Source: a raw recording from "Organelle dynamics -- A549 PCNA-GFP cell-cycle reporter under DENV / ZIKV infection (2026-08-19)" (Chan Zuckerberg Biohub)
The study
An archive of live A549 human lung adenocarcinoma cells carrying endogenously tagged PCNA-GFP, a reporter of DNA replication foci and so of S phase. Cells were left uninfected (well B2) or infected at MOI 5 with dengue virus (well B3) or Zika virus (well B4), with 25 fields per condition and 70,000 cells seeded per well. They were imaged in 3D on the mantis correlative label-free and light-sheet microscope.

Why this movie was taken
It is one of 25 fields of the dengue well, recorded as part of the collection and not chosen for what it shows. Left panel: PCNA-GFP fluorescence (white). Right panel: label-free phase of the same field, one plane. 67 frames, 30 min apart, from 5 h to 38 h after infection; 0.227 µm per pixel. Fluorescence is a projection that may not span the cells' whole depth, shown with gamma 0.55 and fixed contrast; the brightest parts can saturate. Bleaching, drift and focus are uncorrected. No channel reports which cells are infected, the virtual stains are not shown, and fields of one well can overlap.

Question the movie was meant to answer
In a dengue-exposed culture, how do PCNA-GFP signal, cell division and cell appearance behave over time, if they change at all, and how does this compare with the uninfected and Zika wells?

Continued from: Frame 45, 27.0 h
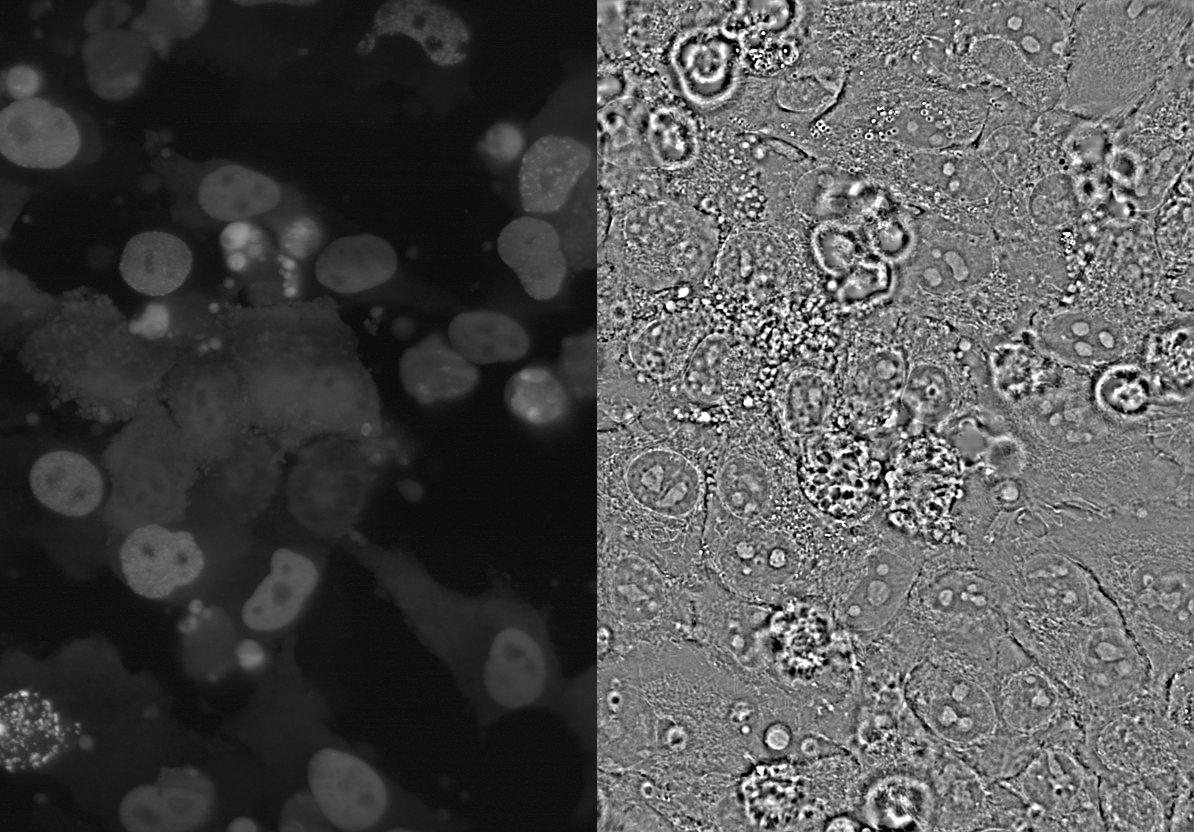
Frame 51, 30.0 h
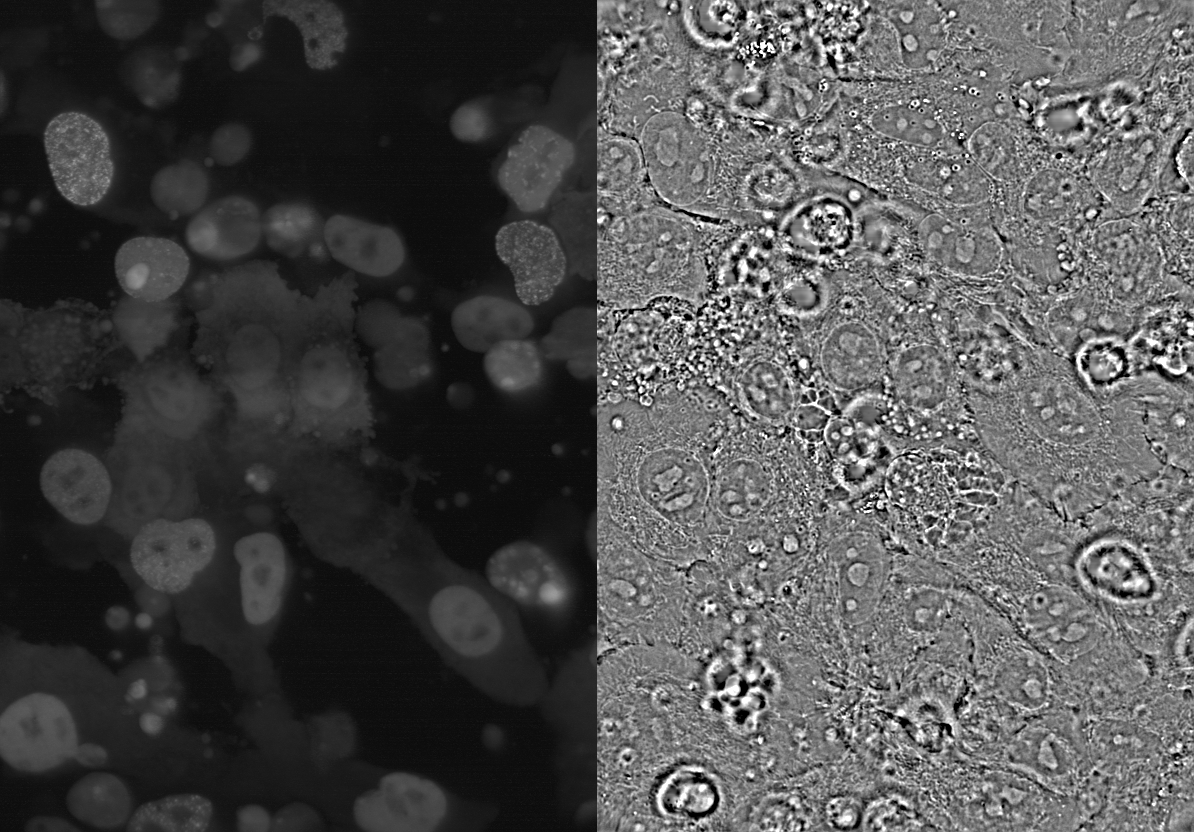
Replication still finishes, and resumes, in surviving cells, but death continues and no clear new mitosis appears. The budded nucleus dropped most of its large late-S foci by 28 h and was smooth by 28.5 h as its last clamps unloaded; a small PCNA-positive body still sits beside it at 30 h, probably a micronucleus. A nucleus near the upper left gained foci by 28 h and the bilobed nucleus near the right edge by 30 h. Neither looks like a first entry into S: the bilobed one had been focal until 20.5 h and mottled or smooth for 9 h since, and the upper-left one was probably focal at 25–25.5 h. Stalled replication that restarts is one explanation, repair-related PCNA loading another.

Above the recent daughters, an oval, foci-free nucleus lost its outline by 27.5 h as its cell became densely granular and then blebbed, probably apoptosis outside S phase.

The two granular bodies flattened into a coarsely vacuolated area with very little PCNA and at most a faint nuclear outline in phase by 30 h. If these are daughters of the delayed mitosis, they are badly stressed.

At least two daughters now show faint PCNA nuclei within still-bright cytoplasm, more than 5 h after division. Nuclear re-accumulation is therefore severely slowed but not abolished; the cause, viral or otherwise, remains unknown.

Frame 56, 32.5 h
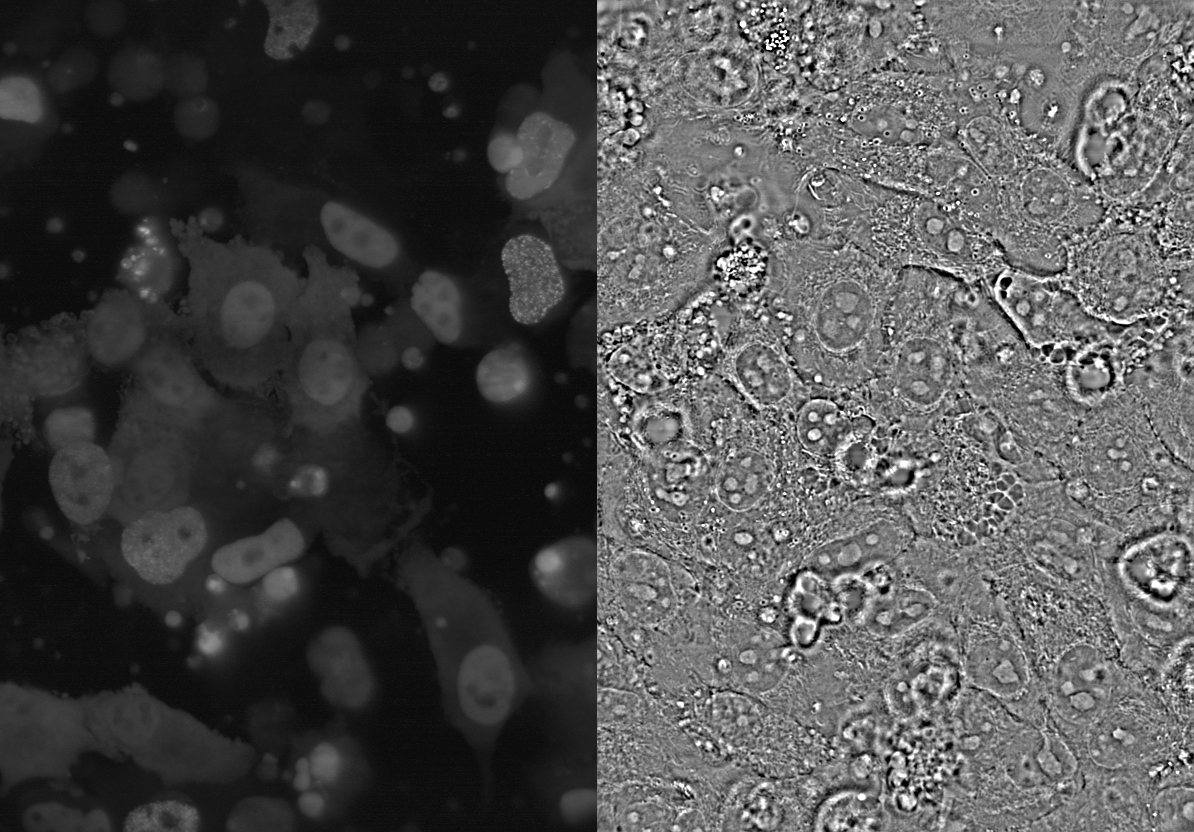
Division returns while apoptosis continues, so the culture is not arrested even at 32.5 h. The formerly budded nucleus, smooth since 28.5 h, released its PCNA through a rounded cell by 31 h. Two blebbing lobes lay there by 31.5 h and have since flattened, probably daughters with only faint PCNA nuclei so far. Its G2 of about 2.5 h matches the shorter ones earlier in this field. A cell with almost no PCNA-GFP also shows a metaphase plate in phase at 31 h.

Death takes cells from different cycle states. The round nucleus, faded from fine foci to specks since about 21 h and overlain by a bright PCNA-positive body, possibly an apoptotic fragment, condensed by 31.5 h and broke into scattered puncta. A smooth nucleus at the lower edge collapsed by 32 h among dense vesicles; it had completed S by 22.5 h, so it spent about 9 h without dividing. The upper-left nucleus kept its foci until 32 h while its cell margin retracted; a smooth, compact body nearby at 32.5 h is probably its collapsed remains. Focus fading is thus not a required immediate prelude to death.

In the older daughters, PCNA nuclei now stand out above persistent cytoplasmic signal, so re-accumulation is recovering slowly, about 9 h or more after division.

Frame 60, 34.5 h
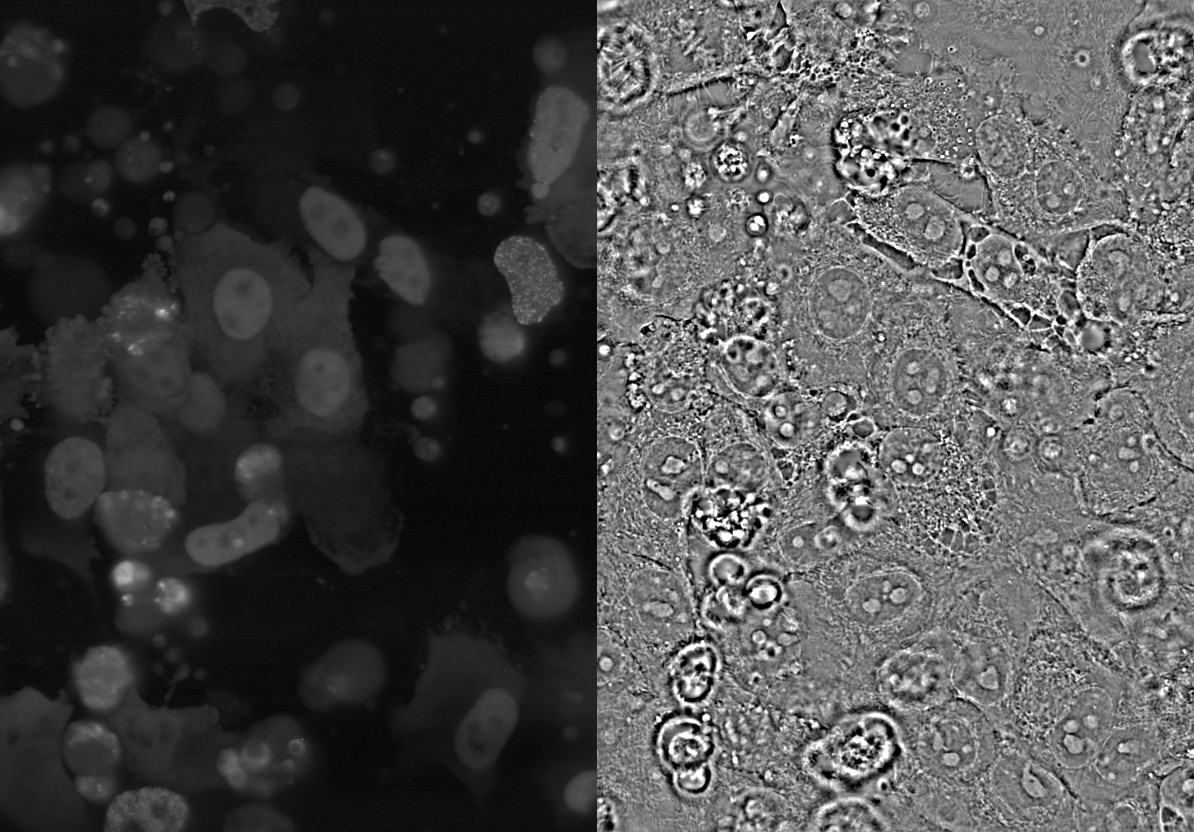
Apoptosis strikes a nucleus that never completed S phase, while older daughters keep rebuilding their nuclear PCNA pool. The nucleus with two prominent nucleoli entered S at 12.5 h, lost most of its focal contrast at 19 h and then kept only a faint, fine mottle for over 13 h. It had shrunk and brightened by 33 h, as its cytoplasm became densely vesicular, and by 34–34.5 h its cell was a rounded, blebbed mass with punctate PCNA. Execution took one frame interval, but stalled or very slow replication long preceded it.

The smooth, compact upper-left body broke into several pieces by 33 h, supporting the earlier call of collapsed remains. Near the top, a spread cell became densely granular and rounded up by 34 h with almost no PCNA-GFP, so fluorescence alone undercounts deaths.

In the older daughters, nuclei now stand out more clearly from the cytoplasm: re-accumulation is slow but continuing. The right-hand kidney-shaped nucleus stays sharply focal. The left oval nucleus keeps the faint mottle it has had since about 22.5 h, and the upper-right one still carries residual foci long after coarsening at 24–25 h, so neither has cleanly left S. No new mitosis is evident.

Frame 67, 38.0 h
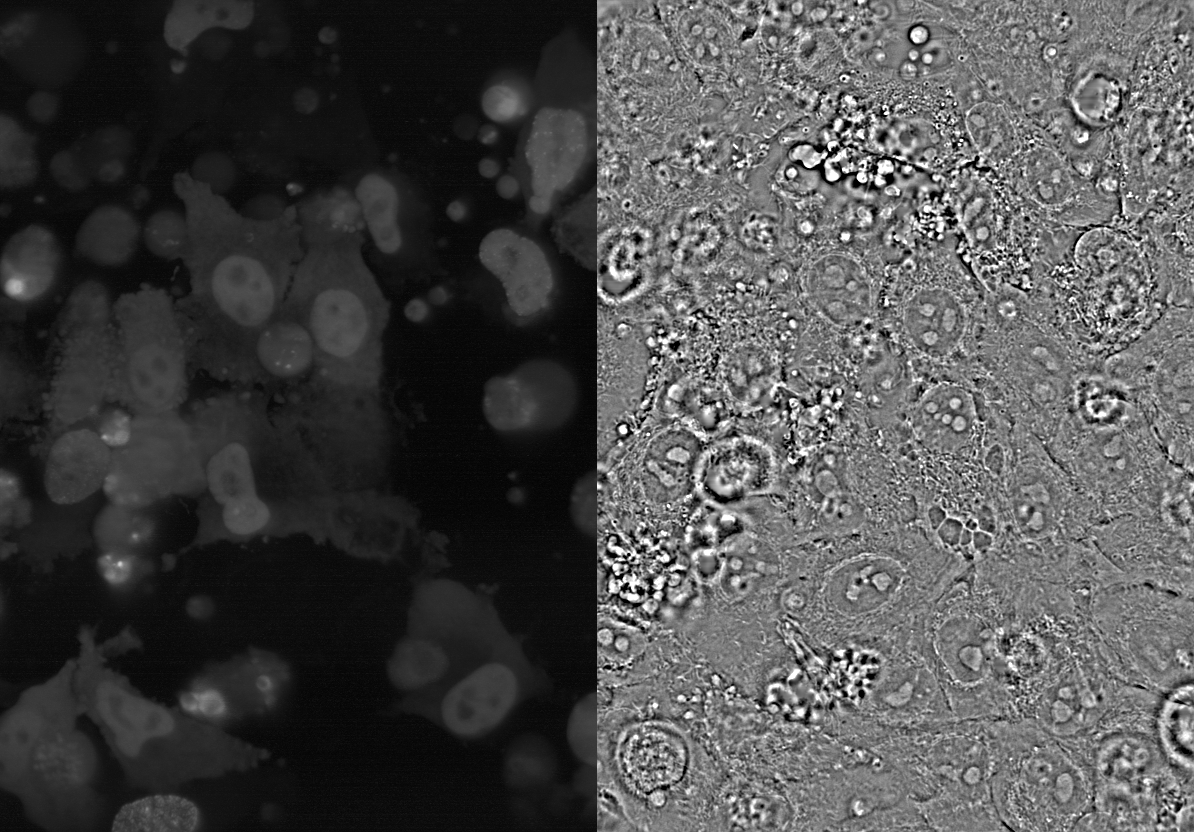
The culture ends mixed: some cells still replicate, others die, and no clear new mitosis appears between 34.5 and 38 h. The right-hand kidney-shaped nucleus, the formerly bilobed one that had regained its foci at 30 h, lost them again within one frame, by 35 h, and stayed smooth with nucleolar shadows. It never showed the coarse late-S pattern, which favours aborted over completed replication; its increasingly granular cell raises the possibility of stress. The bottom-edge nucleus remains focal, so replication persists, and the left oval keeps its fine mottle nearly 20 h after entering S.

Near the top, two neighbouring cells with smooth nuclei became densely vesicular by 37 h. By 38 h one nucleus is narrowed and the other replaced by a blurred, punctate body, probably apoptosis.

The older daughters survive with clear PCNA nuclei but persistent cytoplasmic signal, so recovery remains incomplete. A lower-left cell also now shows a distinct nucleus.

Deaths and slow re-accumulation are compatible with infection, but attributing them to dengue requires the uninfected and Zika wells.

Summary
In these A549 cells, PCNA clamps gather into foci when DNA replicates, are released when S phase ends, and spread through the cell when the nuclear envelope breaks down at mitosis. From 5 to about 13.5 h the asynchronous culture cycled without obvious trouble: nuclei gained fine foci, coarsened into late S, became smooth and divided. S phase lasted about 13–16 h in nuclei followed from start to end, and G2 about 1–4.5 h. Later, some nuclei stayed smooth for far longer after S: one for 11 h before a probable, damaging mitosis, another for about 9 h before dying.

From about 14 h, and in a wave around 19–22.5 h, nuclei lost fine foci without the coarse late-S stage. The first clear death, at 15.5–16 h, was one of these. Deaths clustered nearby by 19.5 h and spread from about 24 h. Mitosis continued sporadically to 31–31.5 h, including in cells too poor in PCNA-GFP to score by fluorescence. Daughters born around 21.5–23.5 h regained nuclear PCNA very slowly. By 38 h few nuclei were focal, and survivors lay among apoptotic remains.

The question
This movie answers it partly. About 60% of scored nuclei were focal from 10 to 20 h, 32% from 20 to 25 h, 18% from 25 to 34 h and 6% thereafter. Divisions became rarer without complete arrest, and blebbing, vesiculation and fragmentation became widespread.

Other fields give a limited comparison. Two sparser uninfected fields also ended with few focal nuclei (22–25% after 34 h), so a low final fraction is not specific to dengue. Their phase texture barely roughened, whereas it rose strongly here and in a second dengue field, and moderately in a Zika field. In the uninfected fields every S exit scored in long tracks passed through coarse foci (6 of 6), against 2 of 8 here. One or two fields per well, unequal density, unmarked infection, imaging stress and bleaching prevent attribution to dengue.

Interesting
1. Skipping late S separates fates. Nuclei that reached coarse late-S foci mostly went on to divide; those that lost fine foci early were not seen to divide and most died, after 1.5–14 h. Some regained foci up to 9 h later before losing them again, which argues for stalled and restarted replication over normal S exit; in other cells, PCNA foci normally grow to a maximum at the end of S (PMC5464964). Confidence is moderate for the pattern, low for the cause. Test with EdU pulses, γH2AX and a viral-antigen stain.

2. Later-born daughters kept PCNA largely cytoplasmic for over 5 h and were incompletely recovered at 38 h, whereas earlier daughters showed clear nuclei within about 1–2 h. Dengue protease lowers several nucleoporins by 24 h in other work (PMC7354628), but a division at about 34 h in an uninfected field also left weak nuclear PCNA 3 h later, so late-culture or imaging stress may contribute. Test with an NLS reporter, reduced light dose and nucleoporin staining.

3. Early deaths clustered beside the first apoptotic cell. Local viral spread, death signals, shared sensitivity or chance are possible. Confidence is low from one field. Test by spatial statistics across all wells, with caspase and viral-RNA reporters.

